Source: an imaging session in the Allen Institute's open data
# Nearly as active as in running, without a step: hidden states of inhibition in mouse visual cortex

Fifty minutes into an hour of watching drifting stripes, a mouse was sitting still when the inhibitory neurons of its visual cortex rose almost to the level they reach during running. They stayed there for 115 seconds. Then they dropped back within about two seconds, and only afterwards did the animal start to fidget. Throughout, the same neurons went on reporting which way the stripes moved.

For eight minutes beforehand, and again afterwards, two sets of inhibitory cells took turns. The sequence resembles a passage through light sleep into rapid-eye-movement (REM) sleep, with the eyes open. That is a guess, because no brain waves, muscle tone or pupil size were available. The session does show that "stationary" covers at least three different arrangements of cortical inhibition, and that visual information survives in all of them.

## The circuit and the experiment

Cortical inhibitory neurons form several families. Parvalbumin (PV) cells mainly restrain the cell bodies of excitatory neurons, and somatostatin (SST) cells their dendrites. VIP cells inhibit SST cells, and so can release excitatory neurons from inhibition. Neurogliaform cells, common near the surface, spread a slow and diffuse inhibition. All are influenced both by local activity and by neuromodulators such as acetylcholine and noradrenaline, which signal the animal's state.

In this five-month-old male, inhibitory neurons of all families carried the calcium indicator jGCaMP8s, so the family of any one cell is unknown. Two-photon imaging followed 410 cell bodies in primary visual cortex, about 11 times a second. They lay in eight planes, each 400 µm wide, from 44 to 282 µm deep: layer 1 down to about the bottom of layer 2/3. Activity is given as ΔF/F, the percentage by which a cell's fluorescence exceeds its baseline, and changes in it as percentage points.

The head-fixed mouse had no task. It saw 1,093 gratings, each drifting for two seconds in one of eight directions, with a second of grey between them. Blocks that varied contrast (5–80%) alternated with blocks that varied drift rate (1–15 cycles per second, or Hz). Six minutes of plain grey divided the hour. Stimulus times, stored 20 seconds early, were realigned, and each trial's contrast and drift rate were inferred from its condition number and the responses.

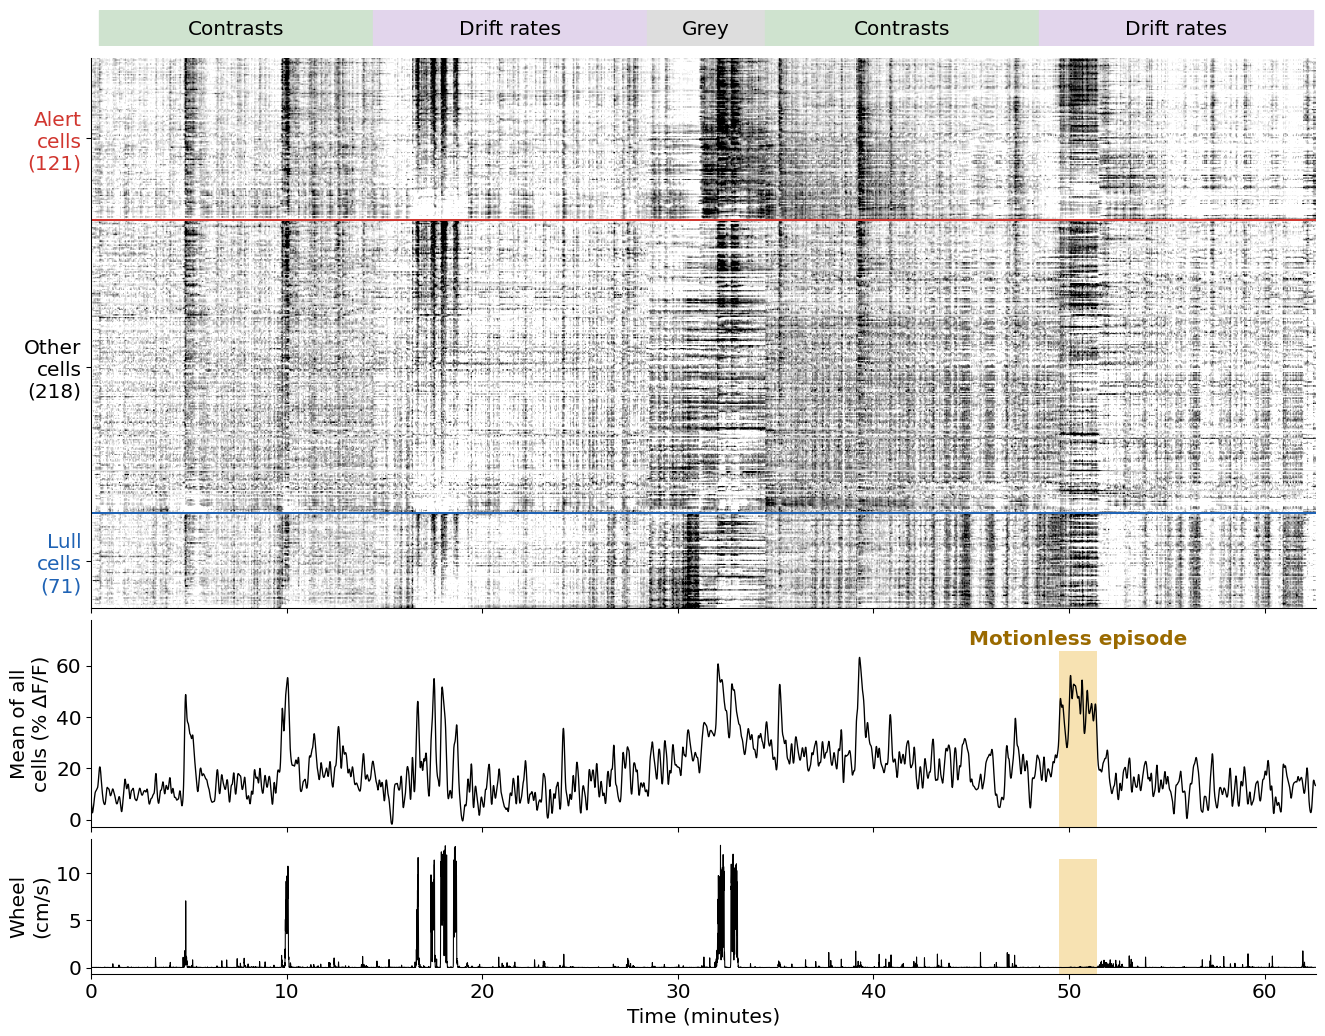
Each row is one cell, with darker meaning more active. The mouse ran for only 103 seconds, and never after minute 34. Running raised 184 cells (45%) by more than one standard deviation of their own activity. It lowered only 9 by as much, nearly all at the edge of the image, where movement can push a cell out of view.

## 1. Two sets of inhibitory cells trade places in a still mouse

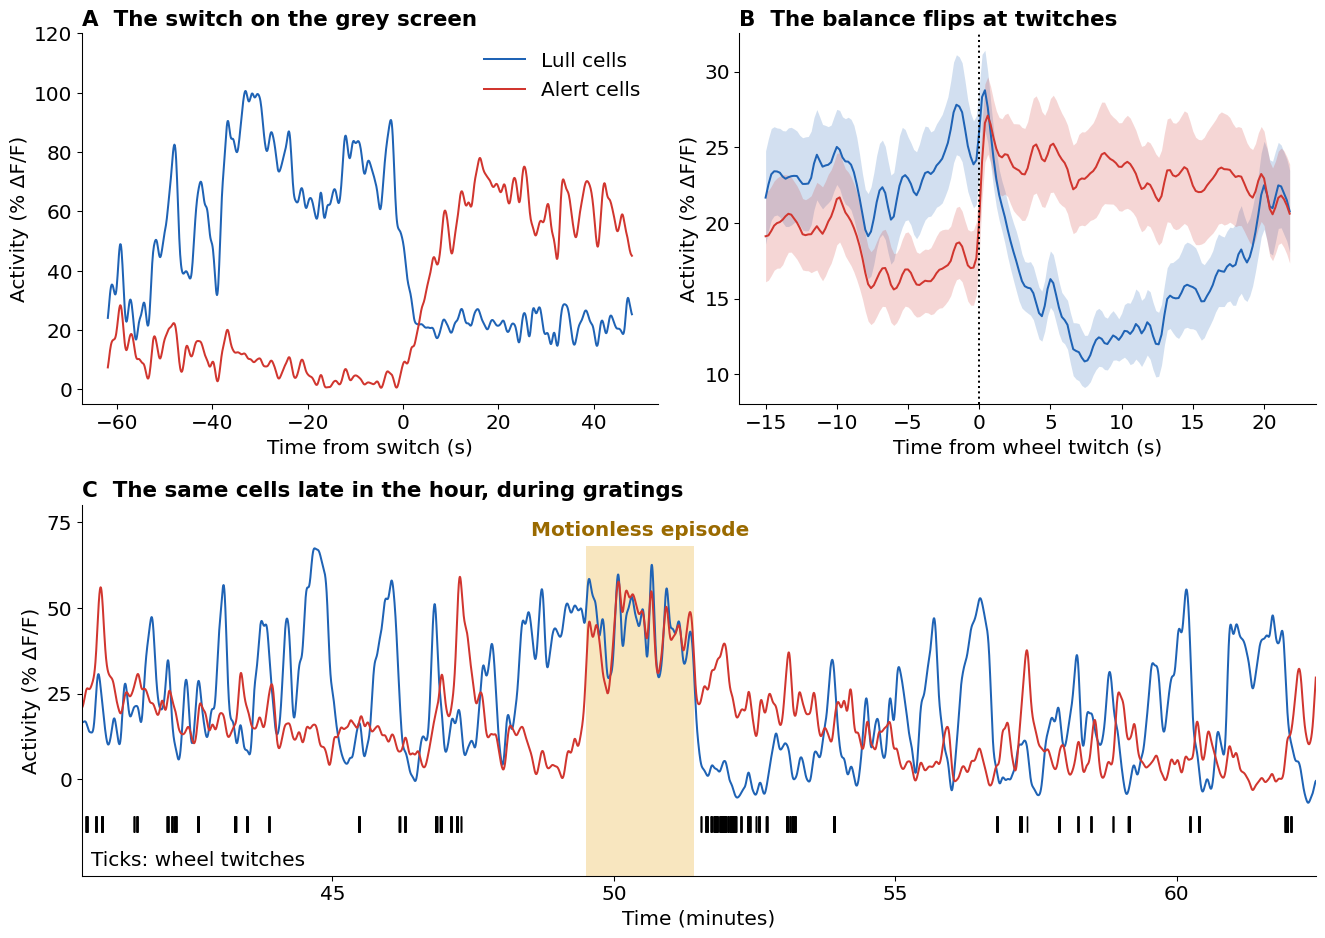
At minute 31, with the screen grey and the wheel at rest, the circuit reorganised within about ten seconds (panel A). Seventy-one cells fell, on average from 77% to 22% ΔF/F, while 121 others rose from about 7% to 63%. Together these are the 47% of cells that moved by more than one standard deviation. Over equal stretches of still grating viewing, the motionless episode aside, typically 1% of cells did so, and never more than 32%. The neuropil, the mesh of fibres around the cell bodies, barely changed on average, so the switch was not a general brightening or dimming.

The mouse twitched ten seconds after the switch began, and ran at 55 seconds. I call the cells that rose "alert cells" and those that fell "lull cells". This one event defines the names, so the rest of the hour is an independent test of them.

The two sets tended to live at different depths. Alert cells made up 48% of the cells at 92–158 µm but only 11% at 180–255 µm, although they were common again (36%) in the deepest plane. Lull cells made up 32% of the cells at 180–226 µm and 11% elsewhere. Lull cells were also larger, with a median cross-section of 164 against 120 µm², a difference that was clear only within the four planes from 92 to 180 µm.

They are not simple opposites. During gratings, running raised alert cells from 13% to 56%, but it also raised lull cells, from 15% to 28%. Nor are they sharply bounded classes: more than half the population lay between them, and groupings drawn from the two halves of the hour agreed only modestly.

Other work offers a possible mechanism. Inhibitory subtypes in this area lie along a molecular axis that predicts how they follow brain state. Those most active in resting, oscillatory states have narrower spikes and express more inhibitory acetylcholine receptors, and those most active in arousal have the opposite properties (Bugeon et al., 2022, Nature). A single rise in acetylcholine could therefore push the two ends apart. My guess is that the small, superficial alert cells include many VIP cells and the larger lull cells many PV cells.

## 2. Late in the hour, the lull cells take over in bouts

The grey-screen arrangement returned during the gratings (panel C). Call it a bout when the lull cells exceed the alert cells by 20 points for at least five seconds. Bouts filled 4% of the first 28 minutes, gathered before the switch, all but vanished for ten minutes after it, and then filled 30% of the last 21. The 17 or so late bouts typically lasted 10–20 seconds, and the longest over a minute. They began irregularly, a median of 44 seconds apart, or nearly twice that on a stricter definition.

Outside the motionless episode, one pattern accounted for nearly half of all slow fluctuation late in the session, and each cell's part in it was predicted by what that cell had done at the grey-screen switch (correlation 0.73). It persisted with the gratings' average effects removed.

Small movements often marked the way back: about half the late bouts ended within three seconds of a wheel twitch, twice the chance rate. Around 32 isolated twitches in the second half of the session, both sets jumped briefly and then parted (panel B). Four to twelve seconds after a twitch, lull cells were down by 10 points on average and alert cells up by 7. Both changes exceeded 99.9% of those at randomly chosen times. The lull cells needed about 20 seconds to recover.

The opposition existed only on slow timescales. From second to second, the two sets rose and fell together, with a correlation of about 0.7 both early and late. Over cycles of 25 seconds to two minutes, their correlation went from +0.39 early to −0.22 late. Strong, fast inhibition of one set by the other would fit this poorly. More probably both share fast local excitation, while a slower signal sets how strongly each responds.

## 3. A motionless episode recruits both sets at once

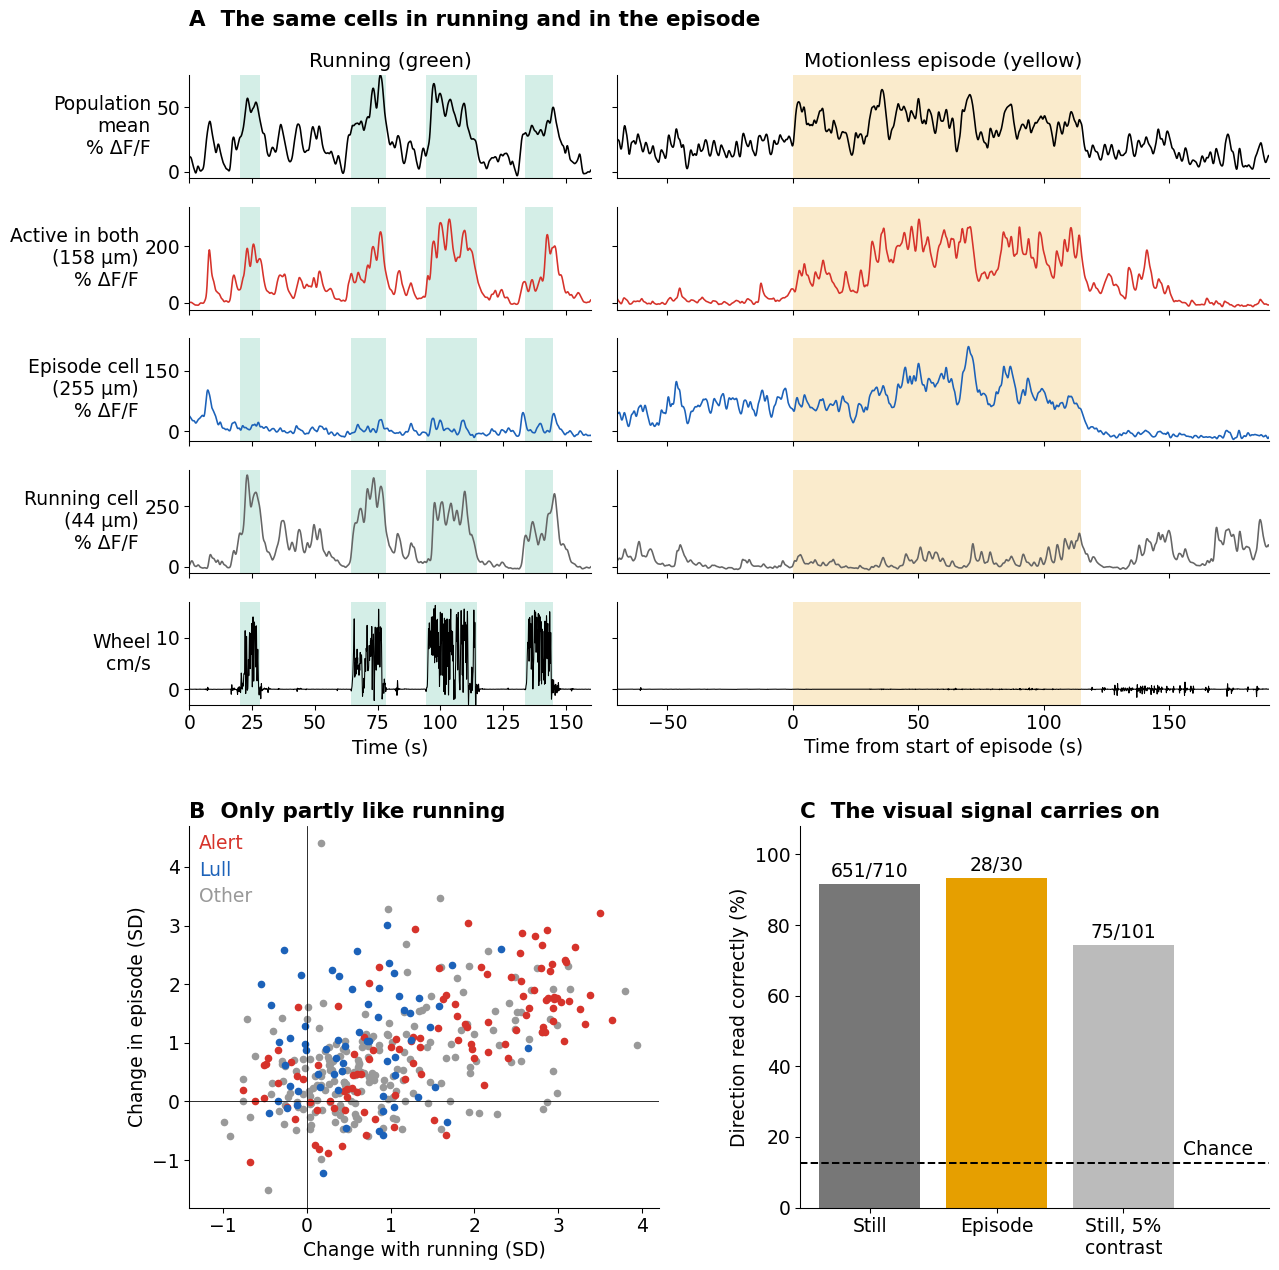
The longest bout led straight into the episode. The lull cells had been high for about 70 seconds when, at minute 49.5, the alert cells joined them. For 115 seconds the population averaged 38% ΔF/F, leaving out two cells cut by the image's edge whose enormous brightening would make it 44%. Under the same set of gratings it averaged 13% during ordinary stillness and 42% during running. Yet the wheel never moved faster than about 0.3 cm/s, and the episode fell within the session's longest spell without appreciable movement, 256 seconds.

The combination was rare in a still animal. Both sets were above 30% ΔF/F for 92% of the episode, compared with 1% of the remaining still viewing time. In all, 170 cells (41%) were more active than in any other equally long stretch of still viewing. An ordinary stretch set such a record for a median of 2 cells, and at most 74.

The episode was only partly a copy of running (panel B). Across cells, the two patterns of change correlated at 0.44, whereas separate running bouts agreed at 0.7–0.9 and the two halves of the episode at 0.87. About 100 cells rose by more than a standard deviation in both states, but a few chose sharply (panel A). One lull cell averaged 94% ΔF/F during the episode and 7% during running, while a layer 1 cell averaged 213% during running and only 26% in the episode.

The ending was abrupt. The first clear twitch came about four seconds after the fall, followed by a minute of fidgeting. Meanwhile the population averaged only about 15%, and the lull cells sat at baseline. The inhibitory cells were thus far more active before the movement than during it. My guess is that a drive which normally accompanies running, such as acetylcholine, arrived without the running.

The tissue did move. The focus shifted by about 1 to 4.5 µm, depending on the plane, and then returned. This probably affects some cells: those that had brightened with the hour's slow drift tended to gain less (rank correlation −0.31), and the most extreme rises and falls were in cells at the image's edge, which may have slid into or out of view. Movement is unlikely to explain the episode. Activity rose in all eight planes, away from their edges too, the recruited cells' rapid fluctuations grew 1.5-fold, and most planes had sat at a similar focus earlier without any such rise.

## 4. The direction of motion is legible in every state

Single inhibitory cells were poor witnesses to direction. Although 352 cells (86%) had a statistically reliable preference, direction explained only 5% of the trial-to-trial variance in the median cell, and more than 20% in just 12 cells.

Together they were excellent (panel C above). For gratings of at least 20% contrast and up to 8 Hz, a weighted sum of their responses identified which of eight directions had been shown on 92% of held-out still trials (chance 12.5%). The same weights were right on 74% of trials at 5% contrast, which they had never been fitted to. Neuropil alone reached 61–85%, depending on the readout, but removing its contribution from each cell left accuracy at 91%.

The signal survived changes of state. Late in the session the readout was right on 99% of trials during bouts and 93% between them. During the episode it was right on 28 of 30 trials, using weights learned entirely outside it; noisier readouts managed about 20. The direction-specific pattern also kept its size, to within an uncertainty of about 11%. The eye must have been at least partly open, and the pathway from it working.

The probable mechanism is pooling, though eye movements, which could not be checked, may contribute. Each inhibitory cell samples many tuned excitatory neurons and inherits a small bias. Because the biases differ, comparing cells cancels their shared fluctuations and leaves the stimulus. Whether the mouse perceived anything is unknown.

## 5. Faint gratings sustain inhibitory activity better than strong ones

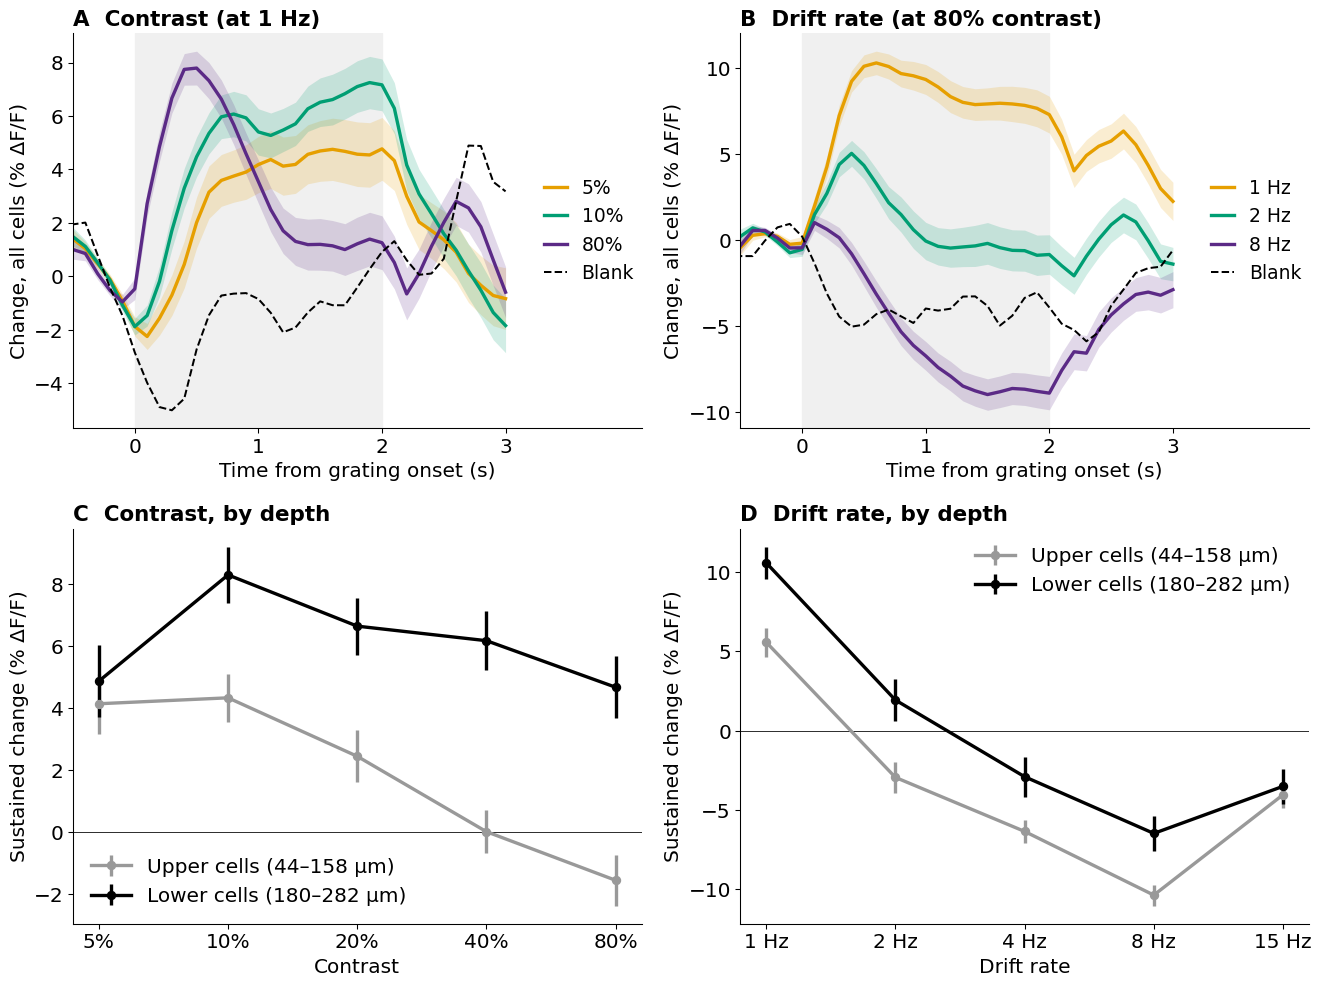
In the still mouse, raising contrast made the population response earlier and briefer (panel A). At 80% contrast, activity peaked half a second after onset, 7.8 points above its starting level, and then collapsed. At 10% it climbed more slowly and was still high when the grating ended. In the grating's final second, the sustained response was 6.3 points at 10% contrast and under 2 at 80%.

The sustained response fell reliably with contrast in 204 cells and rose in 67. This was a stable trait, correlating at 0.87 between blocks half an hour apart. It depended on depth (panel C): 64% of cells in the upper four planes declined with contrast, compared with 36% in the lower four. The upper cells as a group ended below their starting level at 80%, while the lower cells stayed above it.

VIP cells in this area are known to favour low contrast and to be suppressed at high contrast, with SST cells showing the complementary tuning (Millman et al., 2020, eLife). Delayed inhibition from a minority of contrast-loving cells could explain both the collapse and its bias towards the surface. But half of all cells is probably too many to be VIP cells alone, and lull cells declined as often as alert cells (about 60% of each), so a fading of common excitatory input may also contribute.

## 6. Fast gratings lower the activity of most cells

Drift rate mattered more than contrast (panels B and D). At 80% contrast, the sustained response was +8.1 points at 1 Hz, about zero at 2 Hz, −4.6 at 4 Hz, −8.4 at 8 Hz and −3.8 at 15 Hz. The 4 and 8 Hz trials started from different levels but ended at the same low, about 7% ΔF/F. In 347 cells (85%) the response was reliably lower at 8 Hz than at 1 Hz. Only 24 cells showed the reverse, 21 of them at 180 µm or deeper. Both blocks showed the same ordering.

Not all of the fall need be active suppression. The cells rebounded in the grey gap after a fast grating, and on ten blank trials they declined by 3.8 points with no stimulus at all. The further drop at 8 Hz was not statistically secure against so few blanks (p = 0.07).

Context mattered too. The very same grating, 80% at 1 Hz, gave a sustained response of 8.1 points among faster gratings and under 2 among fainter ones. A lower starting level accounts for roughly half of that gap. The rest may reflect adaptation to slow motion in the contrast blocks, where every grating drifted at 1 Hz.

Fast, strong gratings may reduce local excitatory firing, with most inhibitory cells following it down. The few deeper cells that prefer these gratings are candidates for imposing that reduction. Excitatory cells were not recorded, so this remains a guess.

## 7. Spontaneous and evoked activity share the same partnerships

When a grating was repeated, the cells' departures from their usual responses were correlated, at 0.27 for the average pair. On the grey screen the figure was 0.25, and the same pairs were coupled: the pairwise correlations agreed at 0.79. One fluctuation, in which nearly all cells moved together, carried about 30% of the variance in either case. Without it, the agreement was still 0.68.

Distance counted for little. Cells in different planes correlated at 0.27 when within 50 µm of each other sideways, and at 0.25 when more than 300 µm apart. Depth counted somewhat more, with 0.28 for planes under 50 µm apart and 0.23 for those 150 µm or more apart.

The neuropil shared most of this fluctuation, and removing everything it predicted cut the average correlation to 0.05. Since that neuropil consists of the same population's axons and dendrites, common drive and optical contamination cannot be fully separated.

The five strongest grey-screen patterns contained 69% of the response differences between contrasts and drift rates, but only 14% of the differences between directions. Contrast and drift rate therefore mostly move the circuit in ways it already moves by itself, probably through broadly shared excitation. Direction is written in finer differences between cells, which may be why it survives the upheavals of state.

## Was the mouse asleep?

Several known facts fit. Head-fixed mice often fall asleep during imaging, can do so with their eyes open, and show large dilations of cortical arterioles when they do (Turner et al., 2020, eLife). Such dilation could shift the focus. In non-REM sleep, noradrenaline rises and falls every 30–50 seconds, surges at brief arousals, and begins a lasting decline about 40 seconds before REM sleep (reviewed by Osorio-Forero et al., 2022, International Journal of Molecular Sciences). In sensorimotor cortex, PV cells grow more active over the course of slow-wave sleep and are more active still in REM sleep (Niethard et al., 2021, Journal of Neuroscience).

On this reading, the bouts are the troughs of noradrenaline and the twitches are brief arousals. The episode is REM sleep, when acetylcholine is high but noradrenaline nearly absent, and the fidgeting is the awakening. That chemistry could explain why the episode resembled running in some cells and not in others.

Other evidence disagrees. An undiminished visual signal is not the obvious expectation for a sleeping animal. The lull cells as a group gained nothing further when the episode began. The wheel showed faint tremors, which could be the twitches of sleep or the movements of a tense, wakeful mouse. A brief surge at minute 39 also reached running levels with only slight wheel movement, so high activity without running need not mean sleep.

The episode happened once, in one animal. Whatever its name, it shows that the amount of inhibitory activity and the identity of the cells supplying it can change greatly while their visual message persists and the wheel stands still.

